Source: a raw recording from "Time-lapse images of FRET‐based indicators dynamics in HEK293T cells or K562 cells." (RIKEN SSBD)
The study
Clustered protocadherins are cell-surface adhesion proteins involved in neuronal self-recognition. Two separately transfected populations of live human HEK293T cells were mixed and imaged 24 h later by confocal microscopy. One expresses mouse protocadherin γB2 with the FRET donor mTurquoise2 in extracellular domain EC1, the other γB2 with the acceptor Venus in EC5. Both lack the intracellular domain and have optimized linkers.

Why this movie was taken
It is one of a set of acceptor-photobleaching tests comparing original with optimized linkers and matched with mismatched protocadherins; this is a matched, optimized pair. Both panels show the same 27.6 x 7.2 µm field at one donor-acceptor cell contact, in a single plane (60x). Top, cyan: donor (405 nm excitation). Bottom, yellow: Venus excited directly at 515 nm, so not a FRET channel. 60 frames, about 1.04 s apart, 0 to 61.1 s. Between frames 10 (9.3 s) and 11 (10.4 s) a full-power 515 nm pulse was aimed at an undrawn circle 2.8 µm wide, about 31% from the left and 35% from the top of each panel. In this assay, donor brightening there would indicate FRET. Lightly smoothed, enlarged 3x (0.046 µm per pixel), fixed contrast per channel, no drift or fading correction; brightest pixels in both channels saturate.

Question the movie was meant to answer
Does donor or acceptor signal change at the contact after the pulse, where, and how does it behave afterwards?

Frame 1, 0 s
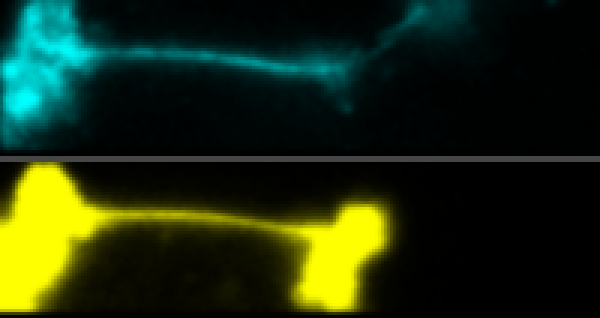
Two HEK293T cells are holding on to each other through protocadherin γB2, which is concentrated along their shared border. Clustered protocadherins bind matching isoforms on the opposing membrane; structural work shows EC1-EC4 of the two partners packed head-to-tail. In that antiparallel arrangement, the mTurquoise2 in EC1 of one molecule should lie near the Venus in EC5 of its partner, close enough for the donor to lose energy to the acceptor. Bleaching Venus would remove that drain, so engaged donors should brighten.

Before the pulse, both proteins share one thin, continuous line, as expected of trans-bound γB2 trapped at a contact. Past its far end, a donor strand diverges without Venus, probably membrane of the donor cell that has left the contact. The faint Venus haze below the line suggests the acceptor cell lies on that side. Both labels are also strong in the mass at the near end, while the mass at the far end is mainly Venus; these could be folded membrane, accumulated adhesion complexes or internal stores, and Venus saturation there would hide moderate changes.

The pulse will hit the thin line, where Venus is mostly unsaturated. Overlap places the partners together only within optical resolution; it does not yet show FRET.

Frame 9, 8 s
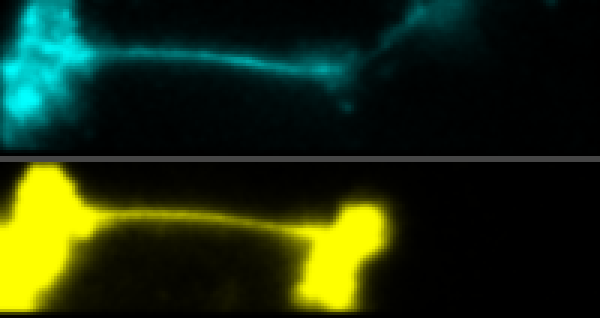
The γB2 contact holds steady in the seconds before the pulse. The thin line where the two cells adhere keeps its course, and mTurquoise2 along it rises by no more than about 2-3%, close to frame-to-frame flicker. The mass at the near end also keeps its internal pattern of donor-rich patches. Any net gain or loss of protocadherin at this border is therefore too slow to see over 8 s, as expected for a contact formed well before imaging. A steady total does not mean the molecules are immobile, since balanced exchange would look the same, and bleaching is what could reveal it.

Venus on the line fades by about 6%, and most simply the 515 nm imaging light is slowly bleaching it, because the donor partner is not lost alongside it. The donor cell's thin membrane beyond the contact flickers around its branch point without measurably moving.

This slow acceptor fading is small and spread along the whole line, so an abrupt local change after the pulse would stand out from it.

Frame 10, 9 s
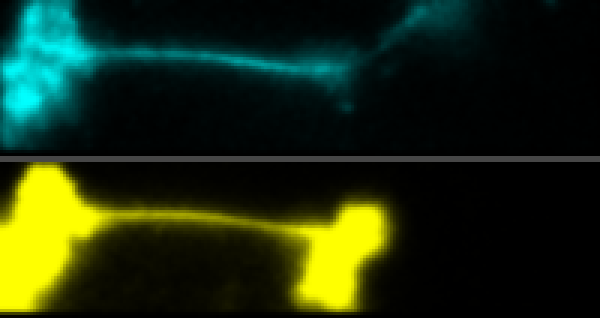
The γB2 contact is unchanged in this last frame before the pulse. mTurquoise2 and Venus still run together along the same thin line between the cells, with no gain or loss beyond flicker. The donor-rich patches in the near mass differ only slightly in outline, too little to count as protein movement.

If the partners are engaged, the donor brightness seen here is already the partly quenched level. Energy transfer happens within nanoseconds, so destroying Venus should release the donors at once, and any brightening should be complete by the next frame and confined to the bleached stretch. A slower change after that would instead point to molecules moving or exchanging partners, or to membrane shifting in the focal plane. With the line this steady, a sudden local donor rise paired with Venus loss would be hard to explain by drift.

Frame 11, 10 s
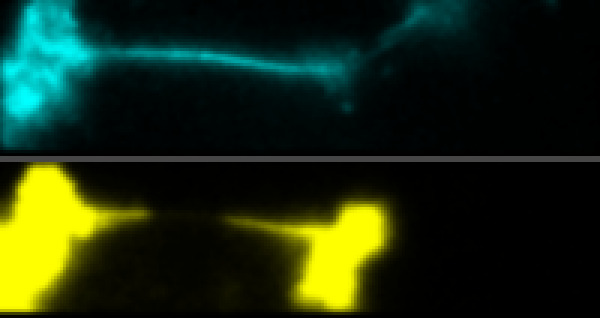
The pulse has destroyed about 90% of the Venus on γB2 in the middle of the contact, and mTurquoise2 there brightens at once by nearly 40%, the result expected if Venus had been draining energy from donors on the opposing cell. A rise this size means the donors in this stretch had been losing at least a quarter of their excited-state energy. Venus is almost gone over about 3 µm, close to the aimed circle, with partial loss for roughly another half micrometre at each end. The donor line still runs unbroken along the same course, so the adhesion itself remains and only the acceptor's fluorescence is lost.

The donor gain follows the Venus loss along the line: similar in both halves of the gap, tapering over the partly bleached edges, and only a few per cent beyond them. Pulse-induced conversion of Venus into a donor-like form, or direct activation of the donor, could mimic FRET, but three mismatched contacts in the same set lost as much Venus with donor changes of only about 4% or less. An acceptor-only control would settle what remains.

Venus still ends fairly sharply at both edges, so little unbleached γB2 has spread inward yet.

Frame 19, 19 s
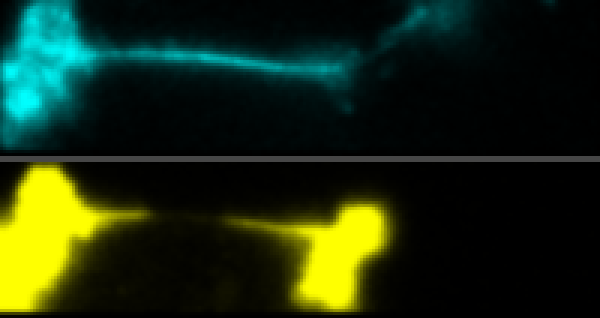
The bleached γB2 stays in place, so the acceptor-side protein at this contact is barely exchanging over 9 s. The Venus gap keeps its width and both edges stay fairly sharp, with no visible refilling from the bright contact on either side. Freely diffusing membrane proteins typically spread a micrometre or more in this time and would have blurred those edges. Because this γB2 lacks its intracellular domain, direct cytoskeletal anchoring through that domain cannot explain the hold; the trans bonds, probably reinforced by cis contacts into a lattice as seen in other protocadherin work, are the likely cause.

mTurquoise2 in the gap holds roughly its post-pulse level, which argues against flicker and fits donors left without a working acceptor. It does not show that the donors are immobile, since any donor entering the gap would also be unquenched. A stable Venus photoproduct would persist too. The donor line also remains bright past the gap's far edge, where Venus survives, so some of that brightness probably reflects donor density rather than unquenching.

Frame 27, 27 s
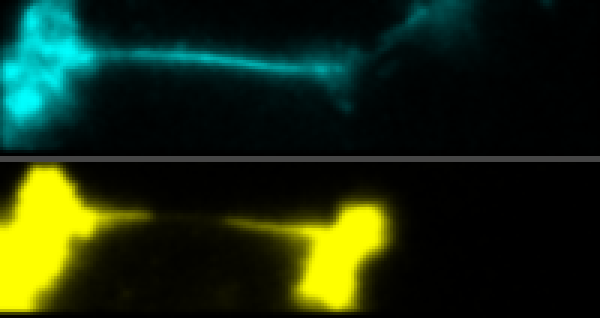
The acceptor-side γB2 is still locked in place 17 s after the pulse. The Venus gap remains dark and about as wide, and its edges have shifted by only a few hundredths of a micrometre and widened by less than 0.1 µm, so neither sliding along the membrane nor delivery of fresh protein from inside the cell is visibly refilling it. Effective diffusion is then probably about 0.002 µm²/s or less, far slower than typical for a free membrane protein. This strengthens the case for a trans-bonded, probably lattice-like assembly, although a small mobile fraction could go unnoticed.

mTurquoise2 along the gap stays about 40% above its pre-pulse level, with no fading beyond flicker. That is expected under FRET: with no intact Venus arriving, nothing can re-quench the donors.

Beyond the gap toward the far end, Venus has faded by about 5% more in these 8 s while mTurquoise2 there has gained about 4%. Imaging light is probably bleaching acceptors slowly, and donors paired with them would be released gradually, the same effect as the pulse in slow motion.

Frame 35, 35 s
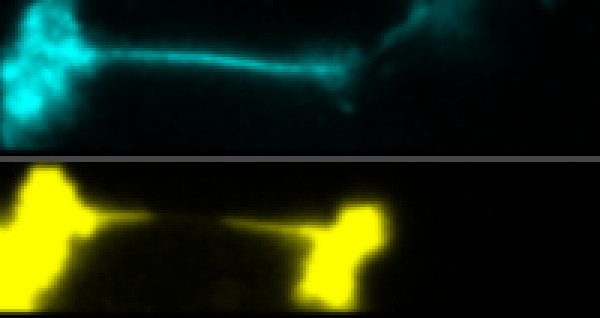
The bleached stretch of the γB2 contact did not visibly change over these 8 s. Venus-labelled γB2 still leaves it empty 25 s after the pulse, with both edges where they were, so the acceptor-side molecules along the line remain held in place.

The gap has also hardly brightened evenly along its length. Yellow fluorescent proteins can be driven into a dark state and recover without any protein moving, which would lift the whole gap at once. Only about 2% of the original signal came back, within the first few seconds, and none since. Most of the Venus was therefore destroyed, so the lack of refilling can be read as slow protein exchange.

mTurquoise2 in the gap stays near its post-pulse level within flicker, as expected if those donors still lack a working acceptor. Outside the gap, Venus continues its slow fading and mTurquoise2 its slow rise, each by only 2-3% in this interval.

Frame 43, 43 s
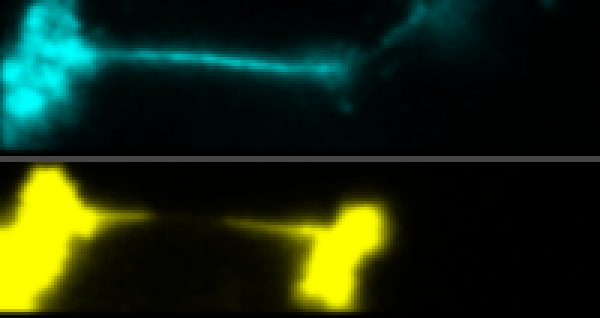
Acceptor-side γB2 has now stayed in place for about 33 s after the pulse, with the Venus gap still dark and both edges where they were. The edges have widened by no more than about 0.1 µm since the pulse, so effective diffusion is roughly 0.001 µm²/s or less.

Single trans bonds probably could not hold the protein this long. Purified γB2 trans fragments dimerize with a dissociation constant near 22 µM (PMC5106212), and bonds that weak often break within seconds. A molecule held by many neighbours in a cis-trans lattice would rebind before it could drift away. The related γB4 forms an ordered zigzag array between HEK293 cells when it lacks its intracellular domain, and not at full length (PMC11830823), so the truncation used here may itself favour such a lattice. Crowding in the narrow cleft could add to it.

mTurquoise2 in the gap stays near its post-pulse level, with beading along the line that shifts from frame to frame and so is flicker. On the unbleached line toward the far end, Venus is now about 15% below its level just after the pulse and mTurquoise2 about 10% above it, as gradual acceptor bleaching in a FRET-coupled contact would produce.

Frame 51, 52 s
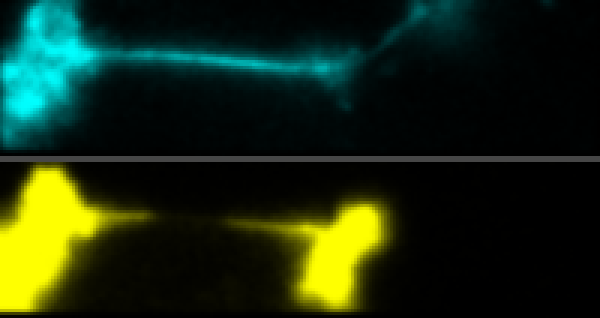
Acceptor-side γB2 is still held in place about 42 s after the pulse, with the Venus gap dark and both edges where they were. mTurquoise2 along the gap stays near its post-pulse level within flicker, so the donors show no sign of being re-quenched.

The unbleached line keeps changing slowly. Venus there has lost a few per cent more since 43 s and mTurquoise2 toward the far end has edged up, while the donors inside the gap, with almost no Venus left to lose, stay level. That contrast fits slow unquenching as imaging light bleaches the remaining acceptors, and is hard to explain by a focus change alone.

The donor cell's thin strand beyond the contact looks a little more continuous than at 43 s, but the difference is within the flicker of its faintest stretch, and nothing suggests that new adhesion has formed there. The adhesive line keeps its course meanwhile, as expected if trans-bound γB2 pins the two membranes together.

Only the acceptor partner's exchange has been tested. A lattice should hold the donors too, but showing that would require bleaching mTurquoise2.

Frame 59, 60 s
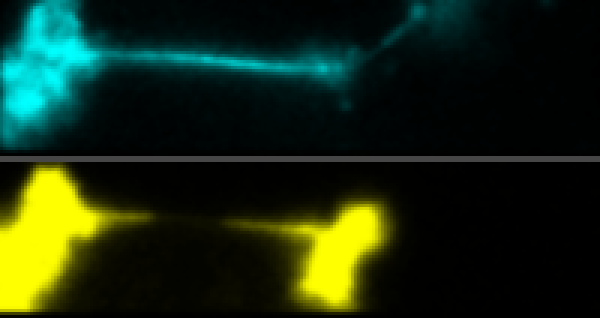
The γB2 adhesion nears the end of the movie still marked where the pulse hit it. Acceptor-side γB2 has not visibly refilled the bleached stretch in 50 s, and both edges of the Venus gap stay where they were. They have widened by no more than about 0.1 µm, so effective diffusion is roughly 0.001 µm²/s or less. mTurquoise2 there remains about 40% above its pre-pulse level, with no sign of re-quenching. On the line toward the far end, Venus is now about 20% lower than just after the pulse and mTurquoise2 about 14% higher, while in the gap both are flat.

The donor cell's strand beyond the contact looks slightly more broken near the branch point again, within its usual flicker.

The prompt, large and lasting donor rise where Venus was lost supports FRET between γB2 molecules on opposing cells. Other matched contacts in the set rise by about 20-35% and mismatched ones by about 4% or less, which argues against a pulse artefact, although an acceptor-only control is still missing. With so little acceptor exchange over a minute, FRET changes at such contacts would probably report adhesion forming or separating more than routine turnover of molecules.

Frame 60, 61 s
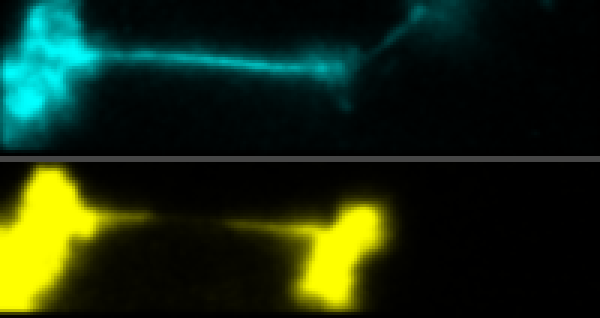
The γB2 contact did not visibly change in this last second. Acceptor-side γB2 still leaves the bleached stretch empty about 51 s after the pulse, with both edges of the Venus gap in place, and mTurquoise2 there keeps its post-pulse level within flicker. The small differences in the donor-rich patches of the near mass are no larger than those between earlier neighbouring frames.

The donor cell's strand beyond the contact looks more continuous near the branch point again, only a second after it seemed broken. A reversal this quick supports reading its changes as faint signal flickering or membrane crossing the focal plane, rather than membrane attaching and detaching.

The movie therefore ends with one abrupt, lasting change made by the pulse, local Venus loss with a donor rise of about 40%, and one slow change beside it, fading Venus with gradually brightening donors on the unbleached line. Both are consistent with FRET across the contact, in an assembly whose acceptor side hardly exchanges within a minute.

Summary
Two HEK293T cells adhere through protocadherin γB2 concentrated along their shared border. In the known antiparallel trans pairing, EC1 mTurquoise2 on one cell should lie near EC5 Venus on the other, so destroying Venus should brighten engaged donors. From 0 to 9 s both proteins shared a continuous line; Venus faded by about 6% and donors barely changed. By 10 s the pulse had removed about 90% of the Venus over about 3 µm, and mTurquoise2 there brightened by about 40%, while the donor line stayed unbroken. From 10 to 61 s acceptor-side γB2 did not refill the gap, whose edges stayed in place and widened by no more than about 0.1 µm, and the donors were not re-quenched. Slow trans-contact exchange, probably in a cis-trans lattice, would explain this.

The rest of the contact was not completely stable. Venus on the unbleached line kept fading, donors beside it slowly brightened, the middle of the line bowed about 0.1 µm toward the acceptor cell, and the masses shifted slightly.

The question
Answered for this contact, apart from one control. Venus is lost at the aimed site between 9 and 10 s and stays at about 10% of its earlier level to the end. mTurquoise2 rises by nearly 40% in the same frame and remains about 40% up for 51 s. The rise matches the Venus loss along the line, in both halves of the gap and across its partly bleached edges. This supports FRET between γB2 molecules on opposing cells, with an apparent efficiency near 30% in the gap, a rough value because about a tenth of the Venus survives. Two other matched contacts in the set rise by about 20% and 33%, while three contacts with a mismatched chimera change by about 4% or less at similar Venus loss. Illumination at yellow-protein wavelengths can by itself brighten cyan proteins by 10-15% (PMC3072413), but the mismatched donors show no such gain. An acceptor-only control would exclude a Venus photoproduct more directly.

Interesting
1. Acceptor-side γB2 hardly exchanges for 51 s although it lacks its intracellular domain; effective diffusion is roughly 0.001 µm²/s or less. E-cadherin becomes faster when its tail is removed (PMC4728362), whereas γB4 without its intracellular domain forms ordered zigzag arrays that the full-length protein does not (PMC11830823). Truncation may therefore promote a γB2 lattice. I am fairly sure of the slow refilling, less of the cause. Compare full-length γB2, contact-free membrane and cis-interface mutants, and bleach mTurquoise2 to test the donor side.

2. Toward the far end of the unbleached line, Venus falls by about 20% after the pulse while mTurquoise2 rises by about 14%, and donors inside the gap stay flat. Slow bleaching by the 515 nm imaging light, with gradual unquenching, is the likeliest reading; moderate confidence, because the flanking donors of the other matched contacts stay level rather than rise, though those of mismatched contacts fall. An unpulsed control at different frame intervals would test it.

3. The near mass shifts by about 0.1 µm in the donor label, and the Venus outlines of both masses retreat by up to a few tenths of a micrometre, part of which is fading of saturated signal. The membranes may be slowly reshaping around a held contact, although focus change is possible; low confidence. Z-stacks with an independent membrane marker, with and without actin inhibition, would test this.

